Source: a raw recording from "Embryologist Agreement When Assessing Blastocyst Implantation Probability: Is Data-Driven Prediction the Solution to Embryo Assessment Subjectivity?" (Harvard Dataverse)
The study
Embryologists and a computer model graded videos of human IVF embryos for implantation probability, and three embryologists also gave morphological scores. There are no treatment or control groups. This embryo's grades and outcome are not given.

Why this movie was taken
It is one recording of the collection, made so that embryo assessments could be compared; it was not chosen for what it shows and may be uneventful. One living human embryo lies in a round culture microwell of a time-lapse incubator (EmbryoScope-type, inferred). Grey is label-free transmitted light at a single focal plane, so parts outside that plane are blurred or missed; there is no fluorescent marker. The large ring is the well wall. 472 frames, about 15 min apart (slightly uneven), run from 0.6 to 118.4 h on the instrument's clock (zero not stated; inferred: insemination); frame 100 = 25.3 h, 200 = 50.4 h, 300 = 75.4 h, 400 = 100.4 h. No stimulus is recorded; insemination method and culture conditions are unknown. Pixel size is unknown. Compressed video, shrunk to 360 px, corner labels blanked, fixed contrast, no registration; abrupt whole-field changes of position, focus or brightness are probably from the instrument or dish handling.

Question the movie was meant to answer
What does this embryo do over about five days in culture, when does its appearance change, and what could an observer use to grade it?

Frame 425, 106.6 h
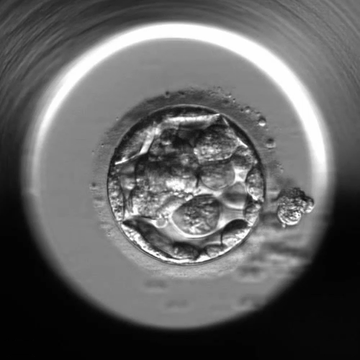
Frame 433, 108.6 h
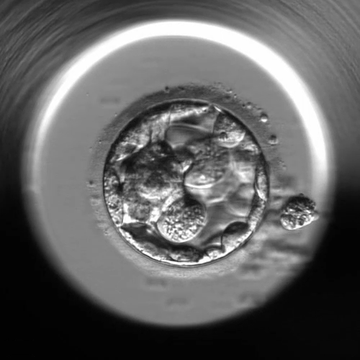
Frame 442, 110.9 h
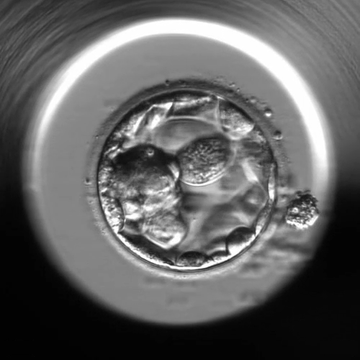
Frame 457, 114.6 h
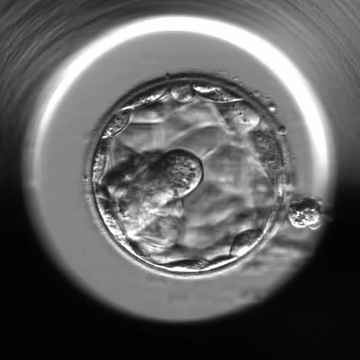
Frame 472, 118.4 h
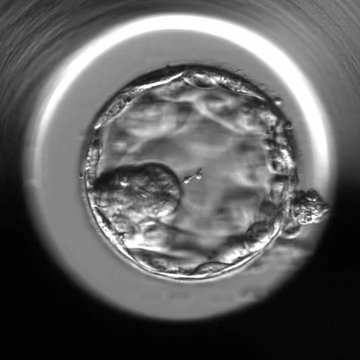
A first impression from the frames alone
A cell bridging the cavity is pulled into the inner cell mass and leaves a string behind. The frames show an oval cell joined to the mass by a narrow neck at 110.9 to 111.6 h and drawn toward the upper rim at its other end. By 114.6 to 114.9 h it caps the mass and trails a fine straight strand toward that rim. Strings between inner cell mass and trophectoderm are known in human blastocysts. Here the origin seems to be caught: inference is that the string is the stretched remnant of a double contact lost during expansion and cell capture, rather than a newly extended protrusion. It also suggests that adhesion to the mass can win a late cell from the wall.

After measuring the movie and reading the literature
A cell leaving the wall trails a string
In one five-day-old human embryo, a cell that touched both the outer wall and the inner cell cluster lost its broad hold on the wall, and a thin string then ran from that same corner of the cell, became beaded, and shrank back about four hours later.

Human blastocysts often carry fine strings across the cavity between the inner cell mass (ICM) and the outer wall. Whether they grow out or are left behind is unsettled in the papers I could open. This recording holds one cell in one embryo where a string seems to be left behind. The decisive tests, membrane labelling, focal stacks and faster frames, cannot be run on it, and none of three other movies repeats the sequence.

At 106-108 h a large granular cell lies between the ICM and the upper-right wall, touching both. Its ICM contact narrows to a neck (frames 434-445), then broadens until the cell caps the mass by 454-457. The wall contact goes the other way: broad to about 444, a cone at 446-450, a cusp at 454-455, then a thin line from a rounded cell. A line test along the cell-to-wall axis found nothing above neighbouring lines at 3 of 3 sampled frames from 440 to 450, and a clear line at 9 of 9 from 455 to 470; it is nearly gone at 471-472. I saw no advancing free tip.

Beads appear at 459-460. From 469 to 472 a two-bead pair closes on the cell, 43 to 21 px, leaving a short stub. A faint wall link is still visible at 469-470, so release of a tether and bead transport along an attached string are about equally likely.

Three results cut against a simple story. Measured width falls from 448 to 452 and then does not keep falling, probably because blurred wall edges enter the measure. My earlier reading that the string lengthened at 464-466 is withdrawn, as a new bead had entered the count. The outer wall is almost still at 464-472, although it expands while the contact is lost. Expansion is therefore a companion, not a shown cause.

Drift is too small, and frames are not repeated. The single focal plane could matter: an older string might have come into view as the ICM turned. I put remnant origin at 0.75. That ICM adhesion won the cell from the wall is untested, and the cell touched both sides from the start.

One other movie, DYYX_1031, has a transient string from a wall cell's cusp; the rest are unresolved. The record does not mention strings and the source paper was unavailable. PMC10366360 already proposes that early contacts are elongated by blastulation. What is left is one watched example, dated to about 110-114 h.

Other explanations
A. New outgrowth from the ICM cell or wall. For: 15-min frames could miss it. Against: the line starts at the shrinking cone, no tip seen at 453-459. About 0.08.
B. An older string, out of plane or from another cell, coming into view as the ICM rotated. For: single plane; blurred wall edges converge there and the ICM does rotate; no line detected before 455 does not exclude this. Against: the line leaves exactly from the cell's cusp. About 0.15.
C. Division bridge: no division of this cell seen at 424-456. About 0.02.
D. For the late shortening: beads travelling toward the ICM along an attached string. For: link still visible at 469-470 while beads move; bead transport is described in human strings (PMC10366360). Against: distal line lost at 471-472. Snap or retraction versus transport about 0.5 each.
E. Drift, compression or repeated frames: drift is far too small and no frames repeat; focus change remains possible and is rival B.

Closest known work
Nearest opened: PMC10366360 (Joo 2023; passages). Same: human time-lapse strings (81.2% of 208 embryos), transport along them, and the proposal that strings form early, probably at compaction, and are elongated by blastulation; growth across the cavity was not detected. Differs: in the passages read, origin is inferred from timing and no cell is followed into a string. Left as new: one watched example, with the contact lost at about 110-114 h.
PMC9366165 (passages opened): strings in 1,002 of 1,267 cycles; says they may come from polar trophectoderm cells migrating to the mural wall; origin called unresolved.
PMC11532623 (passages opened): no such event in the passages found.
PMC8417169 could not be opened. Ebner 2020, Eastick 2022 and Salas-Vidal & Lomeli 2004 are known here only as cited in those papers and may describe similar events.

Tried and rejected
Withdrawn: 'the string lengthens from 36 to 61 px', because a new outer bead enters the count at 466. Withdrawn: expansion as the shown cause. Rejected: a clean snap at 467-468 (faint link to 470; bead identity unclear). Failed: embryo circle fit; strand width after 452; fixed-axis kymograph (string leaves the axis); unrestricted bead detection.

